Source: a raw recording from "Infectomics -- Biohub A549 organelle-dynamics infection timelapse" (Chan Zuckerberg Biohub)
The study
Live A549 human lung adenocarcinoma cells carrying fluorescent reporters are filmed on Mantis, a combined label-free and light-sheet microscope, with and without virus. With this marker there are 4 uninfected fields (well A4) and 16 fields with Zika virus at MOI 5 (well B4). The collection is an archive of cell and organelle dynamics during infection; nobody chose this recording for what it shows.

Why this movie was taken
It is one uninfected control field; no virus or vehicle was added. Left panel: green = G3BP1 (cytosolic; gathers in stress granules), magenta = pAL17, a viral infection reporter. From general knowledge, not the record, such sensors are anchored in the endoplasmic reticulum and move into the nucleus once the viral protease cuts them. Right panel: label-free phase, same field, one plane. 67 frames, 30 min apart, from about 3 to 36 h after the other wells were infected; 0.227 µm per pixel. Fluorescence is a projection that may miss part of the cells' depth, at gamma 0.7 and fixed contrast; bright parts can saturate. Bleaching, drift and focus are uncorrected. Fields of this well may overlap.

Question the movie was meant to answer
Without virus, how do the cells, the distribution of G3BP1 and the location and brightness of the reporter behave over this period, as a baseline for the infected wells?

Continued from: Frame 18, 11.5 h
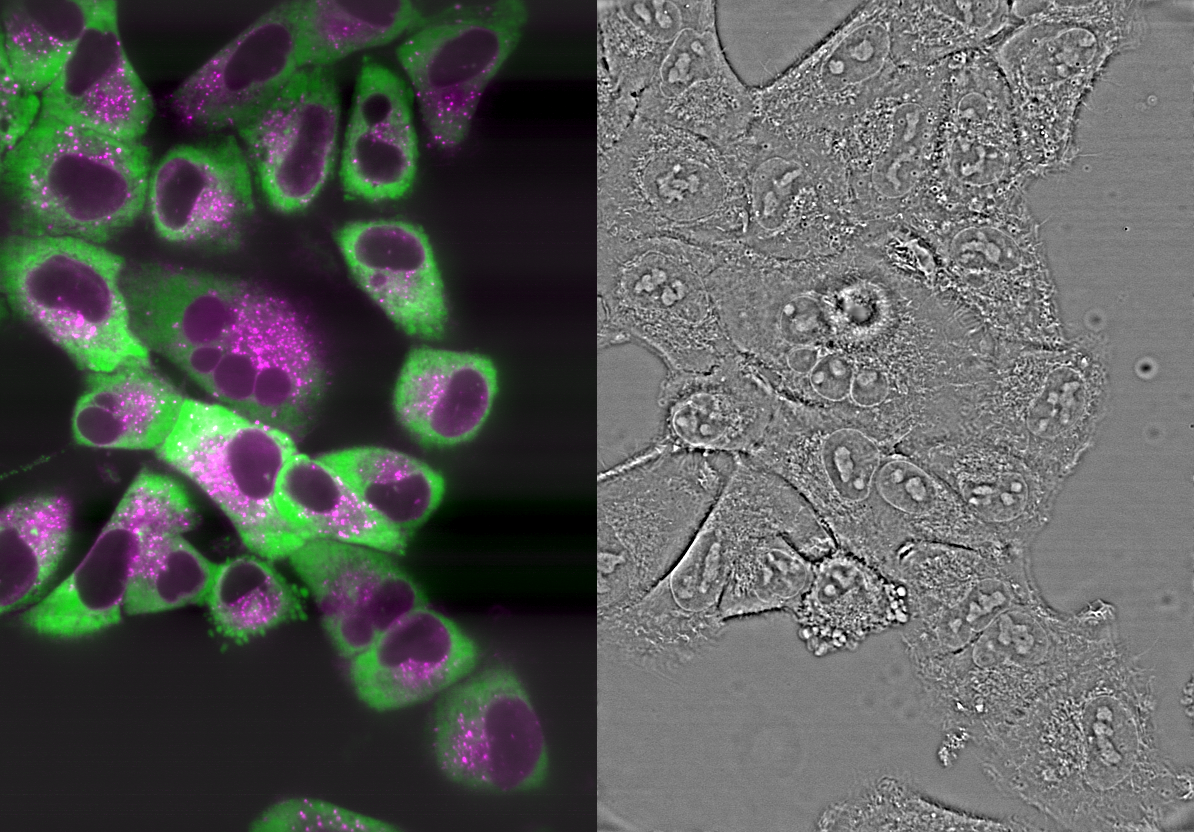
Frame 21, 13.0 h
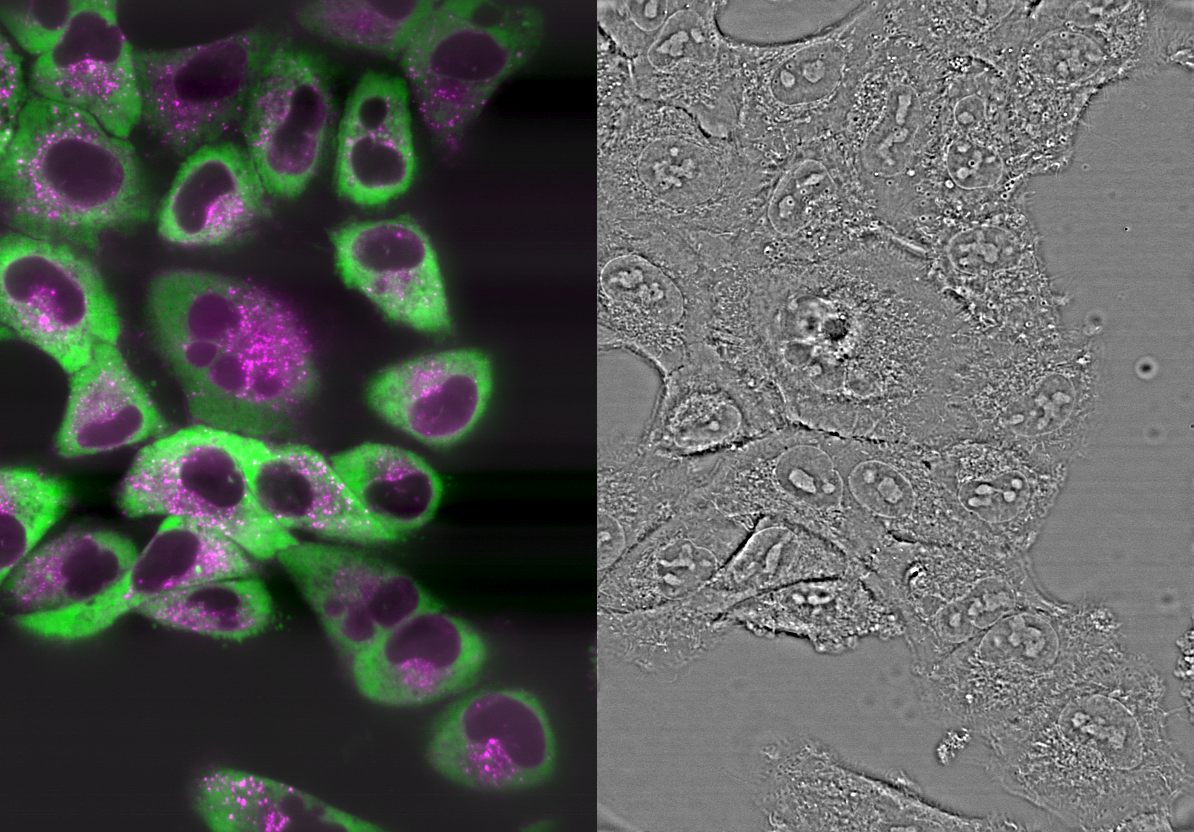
The lower-left cell and the left daughter of the lower pair crawl across each other and appear to trade places. At 12.0 h the daughter's reporter puncta lie over its neighbour's nucleus; by 12.5 h the two nuclear outlines overlap; by 13.0 h they are separate, the dimmer daughter now probably on the far side while the brighter cell trails a G3BP1-rich tail behind. Both keep their own G3BP1 level, which rules strongly against fusion. The crossing also shows how projected puncta can mimic nuclear reporter.

The brighter crossing cell carries one compact G3BP1 focus among its juxtanuclear puncta, about four times its surroundings by 13.0 h and already present at 7.5 h. A single focus lasting hours in a crawling cell is unlike acute stress granules; an aggregate or pericentrosomal body is possible.

The blebbing sister recovers, flattening into a spindle by 12.5 h and losing most of its blebs, so it was not in apoptosis. The upper daughter's two nuclear profiles now appear as one bean-shaped nucleus, favouring lobes over separate nuclei. Its trailing strand is gone.

The apoptotic remnant lies blurred over the multinucleated cell's nuclei, probably resting above the focal plane. Elsewhere G3BP1 is mostly diffuse.

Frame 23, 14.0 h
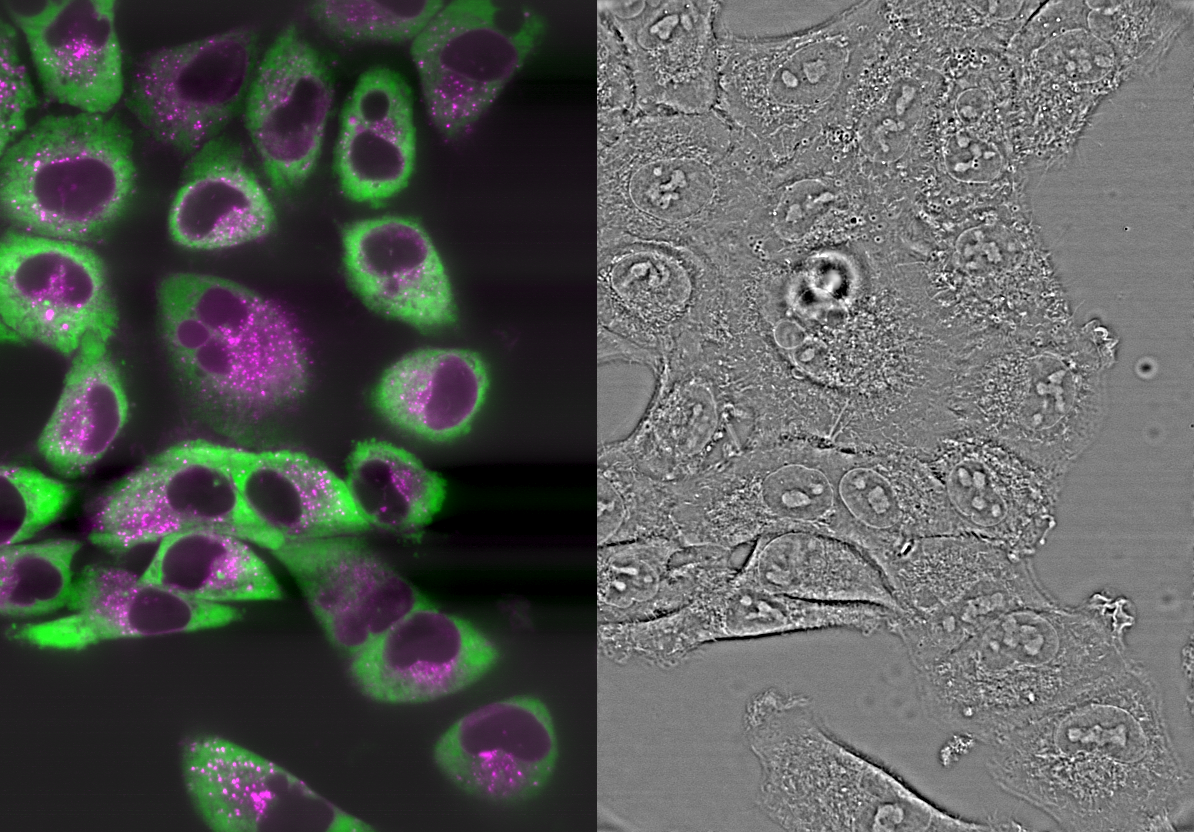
The group keeps remodelling by crawling and changing contacts, with no clear division or death. The brighter lower-left cell completes its crossing: a gap opens between it and the dimmer daughter at 13.5 h, and the tail it trailed thins to a strand by 14.0 h. The formerly blebbing sister stretches and moves back beneath it, so its recovery has lasted.

Above them, the small cell that rested against the brightest pair withdraws its broad base and elongates. Its nucleus turns upright and its reporter puncta shift to one side, probably as the nucleus and centrosome realign. New ruffles curl up along the open edge by 14.0 h, only faintly fluorescent, supporting the earlier ruffle reading.

The apoptotic remnant appears as a ringed, refractile body over the multinucleated cell's upper nuclei and stays dark in fluorescence, as expected of a body resting on top and out of focus.

The crossing cell keeps its single G3BP1 focus through the move. G3BP1 is otherwise mostly diffuse, and nuclear reporter stays faint apart from overlapping puncta.

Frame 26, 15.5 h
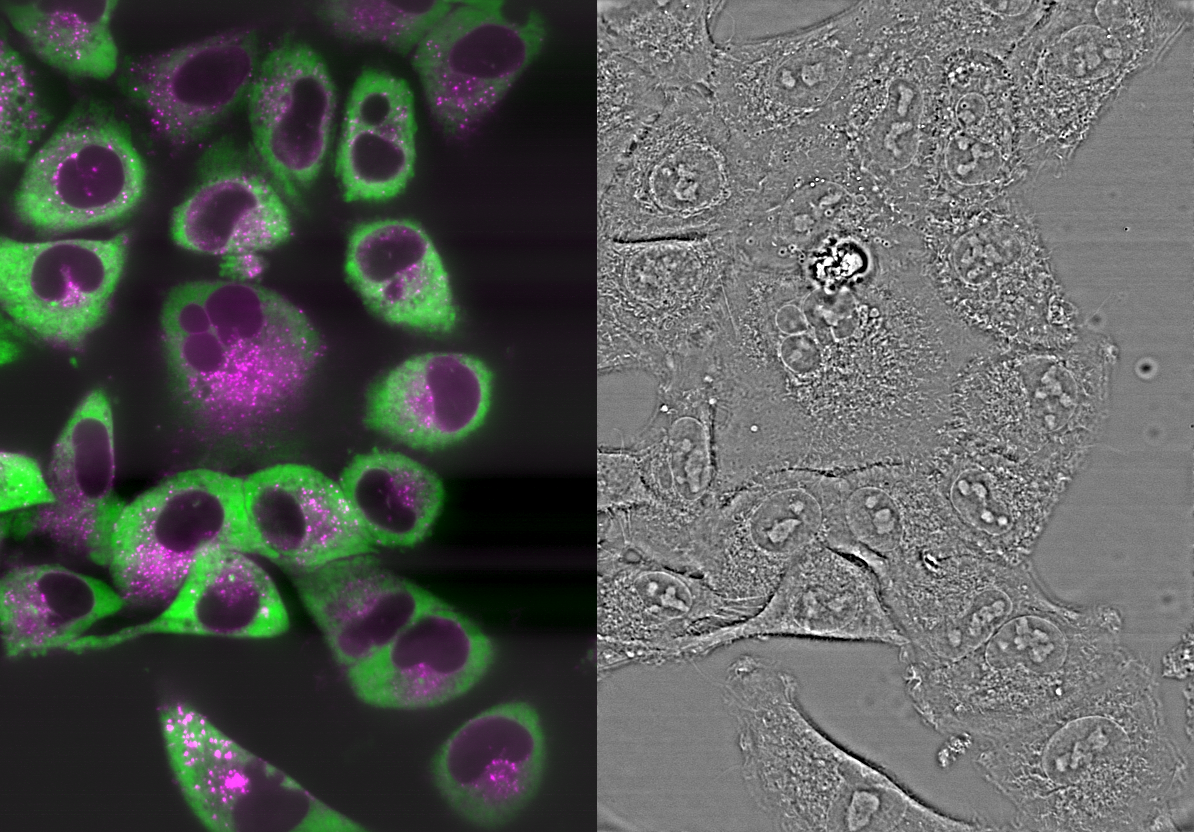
The group keeps migrating without clear division or death, and the cell at the bottom makes its largest ruffle so far. By 15.0 h its front curls into a thick, G3BP1-containing arc, and by 15.5 h the arc has gone. Branched actin probably lifts the poorly adherent leading edge, so this G3BP1 signal is cytoplasm carried in a ruffle, not stress granules.

The cell beneath the brightest pair becomes more compact by 15.0 h, then spreads into a wedge as its neighbour moves away. It keeps a thin G3BP1-rich tail and its single G3BP1 focus, and overlaps the pair's left cell without mixing.

The apoptotic remnant moves off the multinucleated cell's nuclei toward the cell above. G3BP1 returns there at 14.5 h and reporter by 15.5 h, as its phase detail sharpens. This favours movement through the light sheet over complete leakage, and weakens engulfment by the multinucleated cell.

Reporter over one left-hand nucleus resolves into a deep nuclear cleft. In the cell above, puncta ring and overlie the nucleus by 15.0-15.5 h. In RPE1 cells, Golgi ribbons spread around the nucleus in G2 (PMC7290758), so this may be preparation for mitosis; a fold or overlap is also possible, and neither is cleavage.

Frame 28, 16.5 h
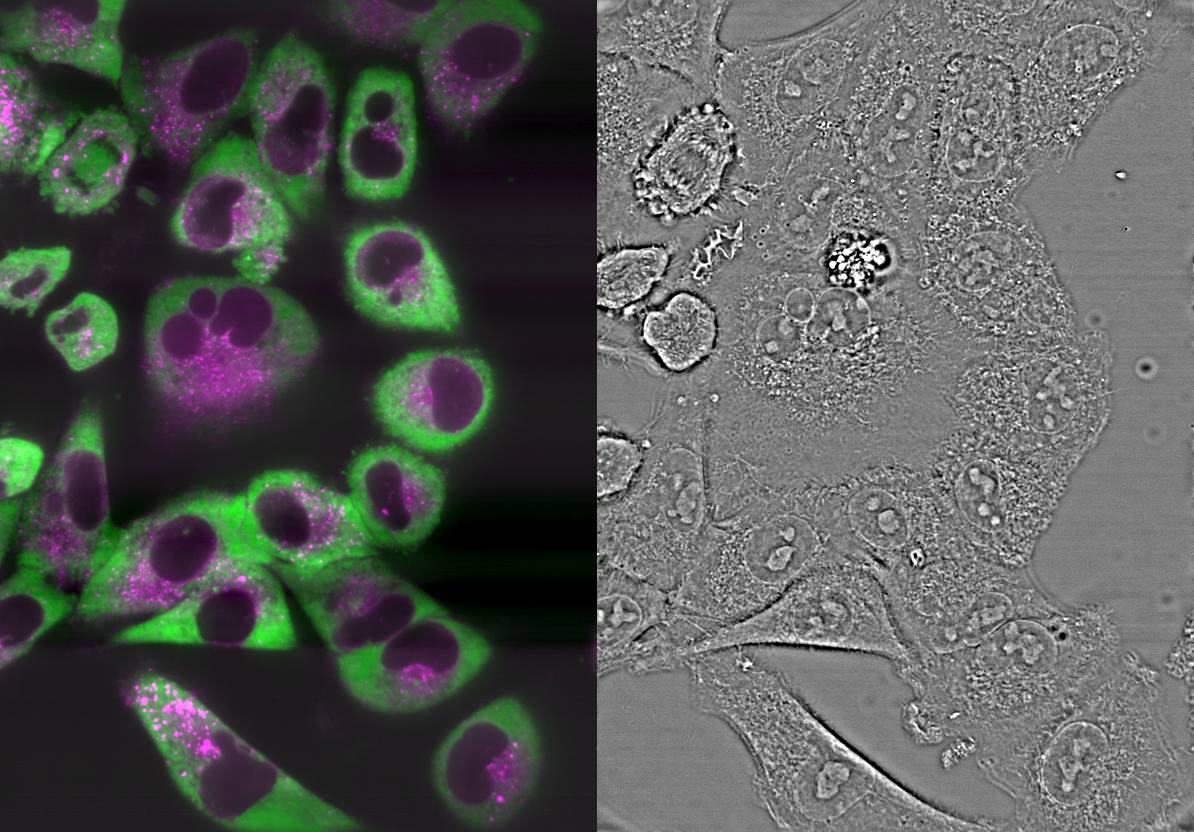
Two left-hand neighbours enter mitosis, the lower one ahead. By 16.0 h it has rounded up on retraction fibres, with a G3BP1-poor metaphase plate across it and reporter puncta off the plate; by 16.5 h it has two daughters whose small, irregular nuclei exclude G3BP1. The upper cell still has a G3BP1-excluding nucleus at 15.5 h, but G3BP1 enters that region by 16.0 h as the envelope breaks down. By 16.5 h it is probably in anaphase: phase shows parallel chromosome bands, G3BP1 fills the midzone between them, and blebs ring its cortex.

These are the cells whose reporter lay within or around the nucleus at 15.5 h, which strengthens a reading of late-G2 or prophase rearrangement. In other cells, dynein and microtubules tear the envelope apart at mitotic entry (PMC5974750), and could have indented it here beforehand. Neither implies cleavage.

The bottom cell ruffles again at 16.0 h, then advances its front. The apoptotic remnant keeps both signals. No clear stress granules form.

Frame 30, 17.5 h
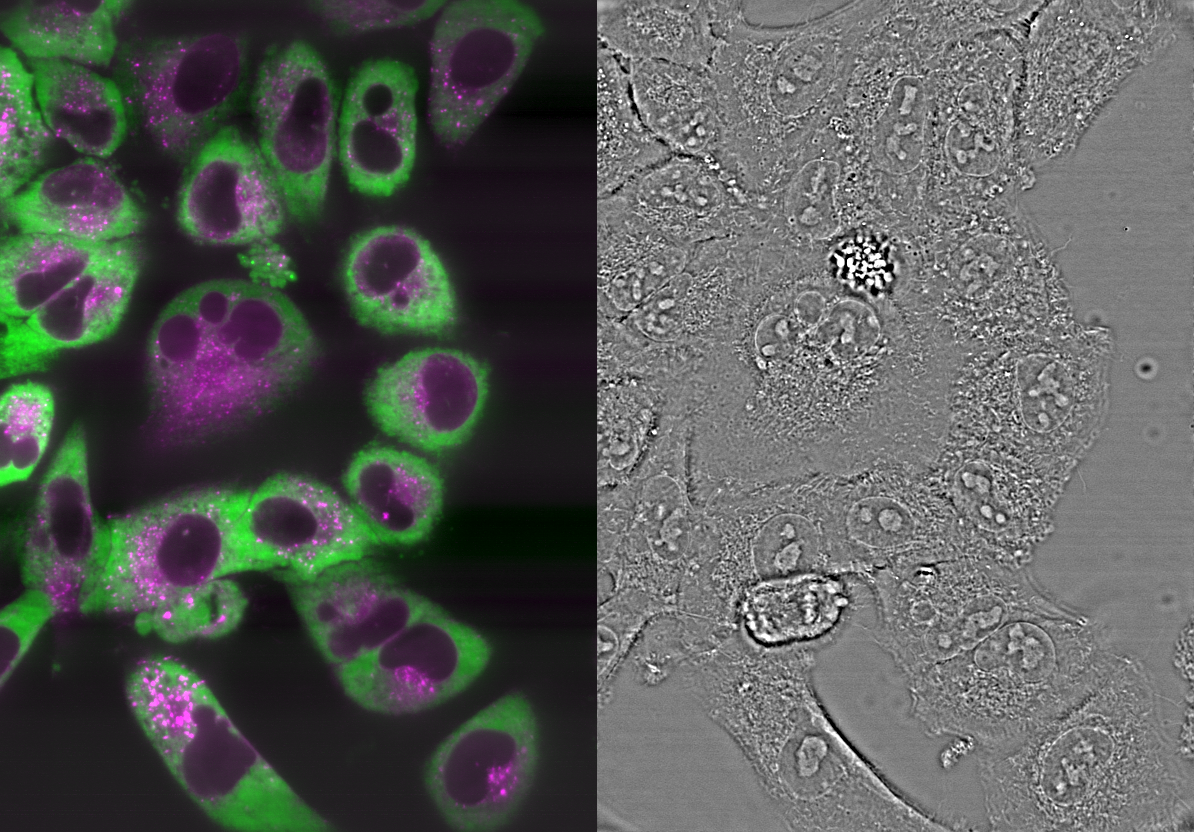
The cell beneath the brightest pair enters mitosis. At 16.5 h it is still a flat wedge with a G3BP1-excluding nucleus; by 17.0 h it rounds up, G3BP1 enters the former nuclear region as the envelope breaks down, and its old tail persists. By 17.5 h it is probably in anaphase: the cell is elongated with blebs at both ends, one G3BP1-poor chromosome band lies off centre with G3BP1 beside it in the midzone, and phase shows dense material toward the other end. Reporter lies in large clumps away from the band. The G3BP1 focus it had carried did not keep it from dividing.

The upper left-hand cell has two daughters by 17.0 h, confirming anaphase. They flatten and regain nucleoli by 17.5 h, with reporter beside or over the nuclei. The lower daughters, apart at 16.5 h, spread together by 17.0 h, nuclei apposed and reporter on opposite sides. A thin line between the nuclei favours re-adhesion, though furrow regression into one binucleate cell remains possible.

A rounded cell at the edge regains a lobed nucleus, probably after dividing with its sister out of view. G3BP1 forms no clear stress granules, and no cell shows convincing reporter cleavage.

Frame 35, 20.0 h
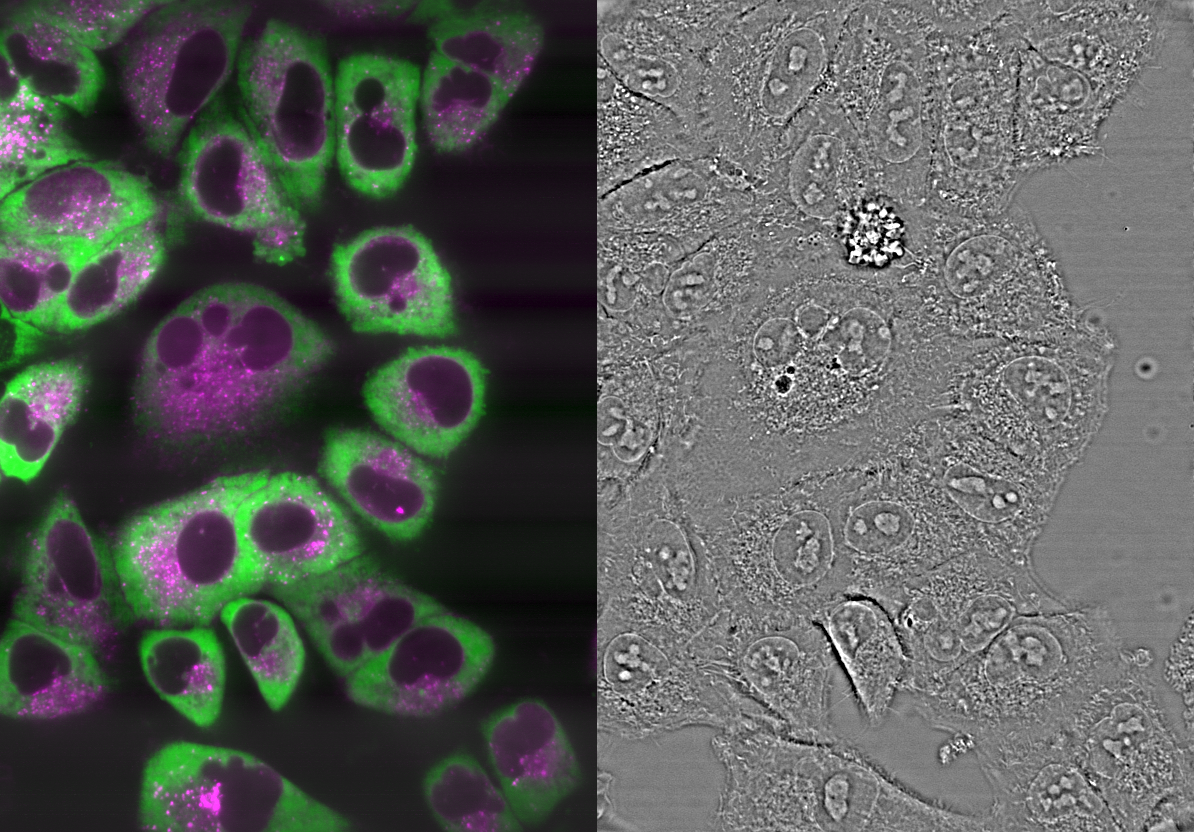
Three more cells complete mitosis, so proliferation, not stress, dominates this baseline. The cell beneath the brightest pair has two daughters by 18.0 h, both with nuclei that exclude G3BP1. The upper-right cell rounds up on retraction fibres at 18.0 h and is two cells by 18.5 h. The lower-right cell, already without a distinct nucleus at 18.0 h, is caught at 18.5 h as a dumbbell, its actomyosin ring probably constricting the furrow; its daughters separate by 19.0 h and flatten. In the first pair, reporter over the left nucleus at 18.5 h settles beside it by 19.5 h, as expected of regrouping endomembranes, not cleavage.

The right cell of the brightest pair shows a line across its nucleus only at 19.5 h, probably its neighbour's lamella overlapping it.

The left-hand daughters' nuclei move apart, with a small round body between them, possibly a micronucleus; failed cytokinesis remains possible. The multinucleated cell gains dark bodies beside its nuclei from 19.0 h, perhaps vacuoles or ingested debris. No clear stress granules form.

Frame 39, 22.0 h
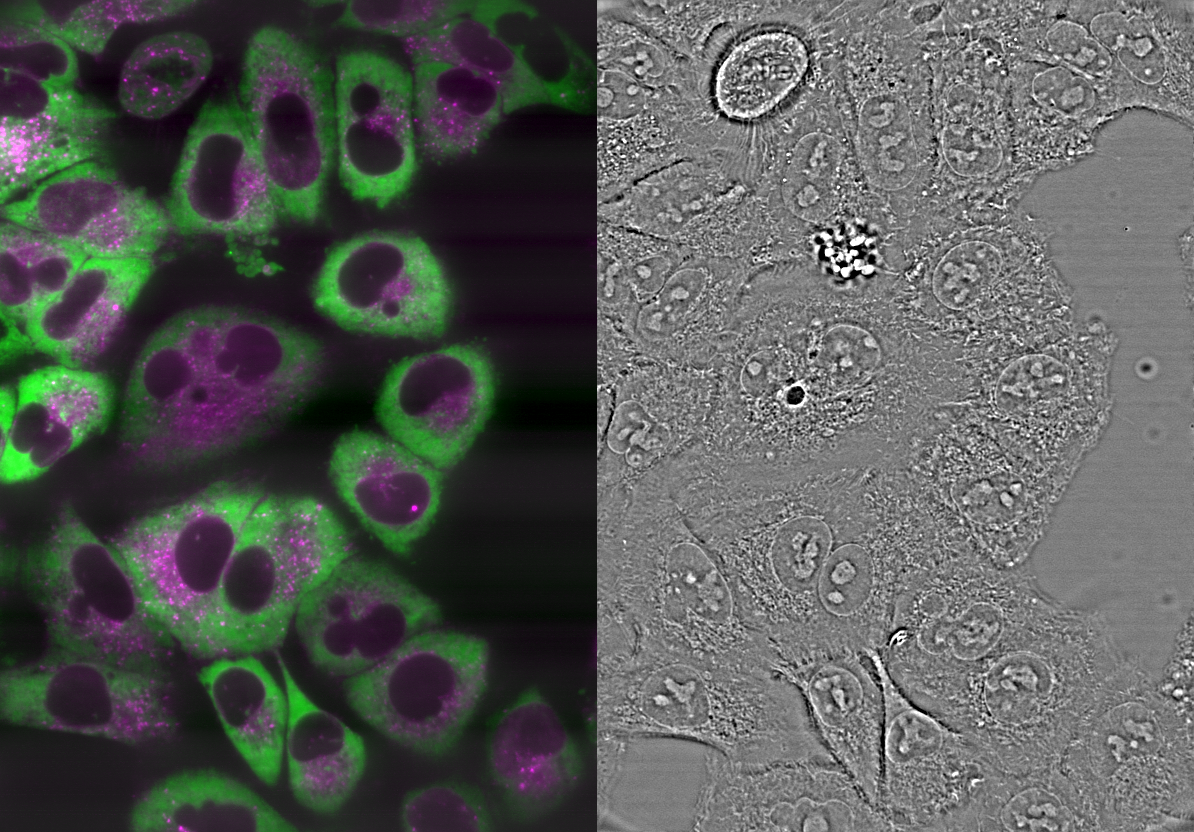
The cell at the upper edge enters mitosis. It is still flat at 21.5 h, with a nucleus that excludes G3BP1; by 22.0 h it is a compact oval on retraction fibres, G3BP1 has entered the former nuclear region, and reporter puncta surround and overlie a darker zone, probably the chromosomes in prometaphase.

In the brightest pair, the right cell's nucleus moves against the shared border by 21.0 h and both cells' reporter lies on the far sides, the contact-induced polarity seen earlier. The border stays visible above the nuclei, which argues against fusion. The two daughters beneath elongate away, the right one trailing a thin tail.

To the right, one nucleus contains fine reporter lines leading toward its juxtanuclear cluster, probably envelope invaginations. Its bright spot persists without a general nuclear rise, so neither suggests cleavage.

The multinucleated cell's dark body excludes both signals, favouring a vacuole, lipid droplet or ingested particle. Cells fill the upper-right gap, and one that arrives by 21.5 h carries G3BP1 but almost no reporter, even in its nucleus, so not every cell could report an infection. No clear stress granules form.

